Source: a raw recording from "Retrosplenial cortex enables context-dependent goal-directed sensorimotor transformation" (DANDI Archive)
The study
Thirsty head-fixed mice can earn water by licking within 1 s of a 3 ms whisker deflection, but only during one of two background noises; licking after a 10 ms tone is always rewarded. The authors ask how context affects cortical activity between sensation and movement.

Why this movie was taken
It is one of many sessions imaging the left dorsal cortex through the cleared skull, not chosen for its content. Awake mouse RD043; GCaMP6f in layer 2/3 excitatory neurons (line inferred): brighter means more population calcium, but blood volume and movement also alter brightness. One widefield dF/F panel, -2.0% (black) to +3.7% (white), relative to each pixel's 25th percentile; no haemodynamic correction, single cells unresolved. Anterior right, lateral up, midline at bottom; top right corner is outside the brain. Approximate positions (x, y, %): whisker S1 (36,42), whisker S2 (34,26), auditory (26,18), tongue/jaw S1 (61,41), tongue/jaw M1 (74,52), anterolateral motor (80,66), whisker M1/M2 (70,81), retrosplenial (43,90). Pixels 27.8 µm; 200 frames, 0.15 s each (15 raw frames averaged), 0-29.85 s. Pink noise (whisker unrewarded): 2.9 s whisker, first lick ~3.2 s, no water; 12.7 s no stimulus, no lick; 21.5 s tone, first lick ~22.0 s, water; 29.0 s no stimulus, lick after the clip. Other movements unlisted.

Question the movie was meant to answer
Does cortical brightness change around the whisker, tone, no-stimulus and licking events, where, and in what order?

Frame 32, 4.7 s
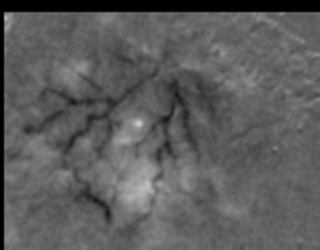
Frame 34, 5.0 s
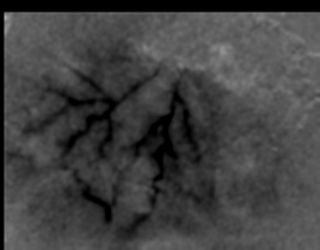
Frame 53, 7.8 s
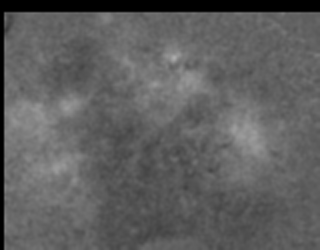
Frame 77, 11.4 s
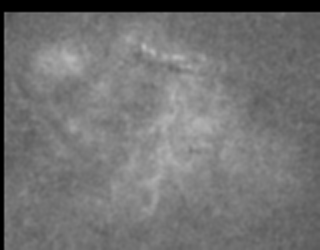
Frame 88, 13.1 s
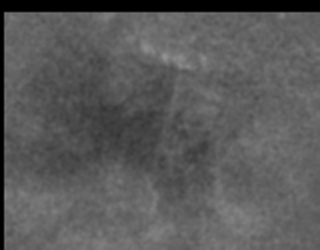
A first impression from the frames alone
The arterial tree dilates in a different branch order and territory in the two lick episodes. Frames: after the first lick, posterior branches darken early (4.2 s) while the main trunk still looks pale, and by 4.7-5.1 s the posterior and middle branches are dark together. After the tone lick, darkening begins at the lateral end of the middle and anterior branches (23.0-23.9 s) and moves medially. The posterior branches serving whisker/parietal cortex stay comparatively undilated, and the medial trunk is darkest at 25.5-25.6 s, after the lateral branches have thinned. Inference: dilation may start where preceding activity was strongest (limb/parietal first; perioral/anterior whisker second) and conduct along the vessel wall in either direction. The 20.6 s perioral burst may have contributed to the second start site. Established work: dilation can propagate upstream along arterioles.

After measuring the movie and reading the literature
Different brain artery branches darken after two licks
In one mouse, the rear branches of a surface brain artery tree darkened about as much as the middle and front branches after one licking bout but less than half as much after another, while the claimed differences in starting point and direction could not be established.

When cortex is active, its supplying arteries widen about a second later. Blood absorbs light, so uncorrected fluorescence shows them as dark branches. The first reader saw different branches darken after two licks and proposed different start sites and travel directions.

The directional part is not established. The second episode has no detectable order from the root (pooled slope +0.028 s/mm, -0.059 to 0.186 after motion regression), and its movement alone can create an apparent order. In the first episode far vessels lead the root after motion regression (-0.073 s/mm, -0.123 to -0.013; near middle trunk about 3.7 mm/s), while movement alone gives the opposite sign. But raw intervals include zero and the near-trunk fit was post hoc. That would be ordinary upstream dilation in one event. The method recovered injected 2.4-4 mm/s spread but not 1.15 mm/s.

The territorial part is seen in both episodes of this one movie. Posterior depth relative to middle and anterior vessels is 1.05-1.15 in the first and 0.42-0.59 in the second over nine window pairs; all four posterior segments fall in eight pairs and three of four in the ninth. The middle trunk rises only from 0.57 to 0.69, and the anterior branch from 0.26 to 0.50. The medial trunk stays dark as lateral branches thin.

Could processing make this? The baseline subtraction is the same for both episodes, so it cannot create the difference. Averaging 15 raw frames to 0.15 s blurs order. Black clipping spoils late peaks but is small when the difference is already present. Movement covers the onsets. Two bouts were picked from a long session, so their typicality is unknown.

Repetition is weak. All five other movies show a dark tree, including the GFP control, so the tree does not require calcium. It is movement-linked rather than lick-specific: the same mouse shows one after a no-lick deflection, and none clearly after two lick bouts. The only other movie with two clear trees after licks does not firmly repeat the shift.

The cause is untested. Regional brightness beforehand partly fits local coupling, but map correlations change sign with lag and RD057's lick window goes the wrong way. Stimulus, reward and movement also differed.

The passages read in the source do not discuss vessels. The nearest opened paper, PMC12337775, already shows distance-dependent recruitment and about 4 mm/s spread in awake mouse pial arteries; variable onset and vessel artefacts are also published. What is left is one movie's change of balance: known biology and a caution for uncorrected post-movement signals.

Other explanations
1. Preceding local activity chose the branches (about 45%, cause untested). For: postparietal mean 1.69 before E1 vs 0.64 before E2; tongue/jaw S1 0.84 vs 1.59; difference-map r=-0.77, shift-null p=0.010, for 20.4-21.2 s. Against: that window is post hoc; lick window r=-0.36, p=0.13; the correlation swings from +0.85 (0.6 s lag) to -0.60 (3.3 s); RD057 gives r=+0.30 in the lick window, though -0.43 to -0.55 at 2.7-3.6 s; whisker S1 peaked at 2.18 at 20.7 s but fell only to -0.35 in E2.
2. Brain displacement. About 5% for territory: it persists in low-movement windows. About 60% that it shaped the apparent lateral start in E2: movement alone produces non-zero slopes there.
3. Bright tissue or baseline beside vessels alters contrast (contributes, about 40%). For: a medial bright patch lasts to about 24 s. Against: posterior tissue itself differs (whisker S1 minimum -1.83 vs -0.35), although calcium and blood are mixed in that value.
4. Movement length, reward or arousal differences (about 35%, not exclusive). For: the tree occurs with a no-lick movement, and the two bouts differ in stimulus and water. Against: none measured; lick trains and other movements are not in the clip.
5. Retrograde conduction. E1 only, about 35%: far-first, near 3.7 mm/s after regression; raw intervals include zero. Opposite directions in the two episodes, about 5%: E2 shows no direction. The slope method recovers injected 2.4 and 4 mm/s in quiet noise but fails at 1.15 mm/s (0.05 and -0.34 for a true ±0.87), so slow conduction is not excluded.

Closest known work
Nearest: PMC12337775 (opened by passages; awake mice). Same: activity-evoked dilation spreads through the pial arterial network by distance from the activated spot, about 4 mm/s, seen with widefield GCaMP plus 530 nm. Differs: placed stimuli, two-photon vessel measurements and gap-junction knockouts; here uncontrolled behaviour and uncorrected fluorescence. Left as new: only the within-tree change of balance between two behavioural bouts, n=1 movie.
PMC7481125 (opened by passages; awake mice): retrograde dilation 1.15 mm/s by diameter, 1.6 mm/s by haemoglobin. Differs: stimulated site, single segments.
PMC8270975 (opened by passages): onset varies across cortical vascular arbors, pial vessels included. Differs: single-whisker stimulus, two-photon.
PMC5003860 (opened by passages): uncorrected GCaMP images show strong haemoglobin vessel artefacts. Differs: methods paper.
PMC7556878 and PMC6286957 (not opened; abstracts): locomotion or forepaw stimulation dilates cortical arteries.

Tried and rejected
Earlier statement that the same-mouse session has no tree: wrong, withdrawn; a tree is clear at 4.65-5.25 s after a no-lick deflection. Its vessel-depth dips then (0.18-0.48) had been dismissed. RD057 as a repeat (1.71 vs 0.84): withdrawn; with clipped pixels masked the ratio still falls from bout 1 to bout 2 in 5/5 window pairs but only from 1.03 to 0.96 and 1.10 to 1.03 in the earliest. Whole-vessel straight-line slopes: insensitive to onset in mid-trunk; replaced by pooled and near-trunk fits, which were post hoc. Motion regression uses templates that overlap E2 onset and blanks 22.5 s. Calcium-darkening map correlations: unstable with lag. First displacement detector found nothing, including visible movements, and was discarded.

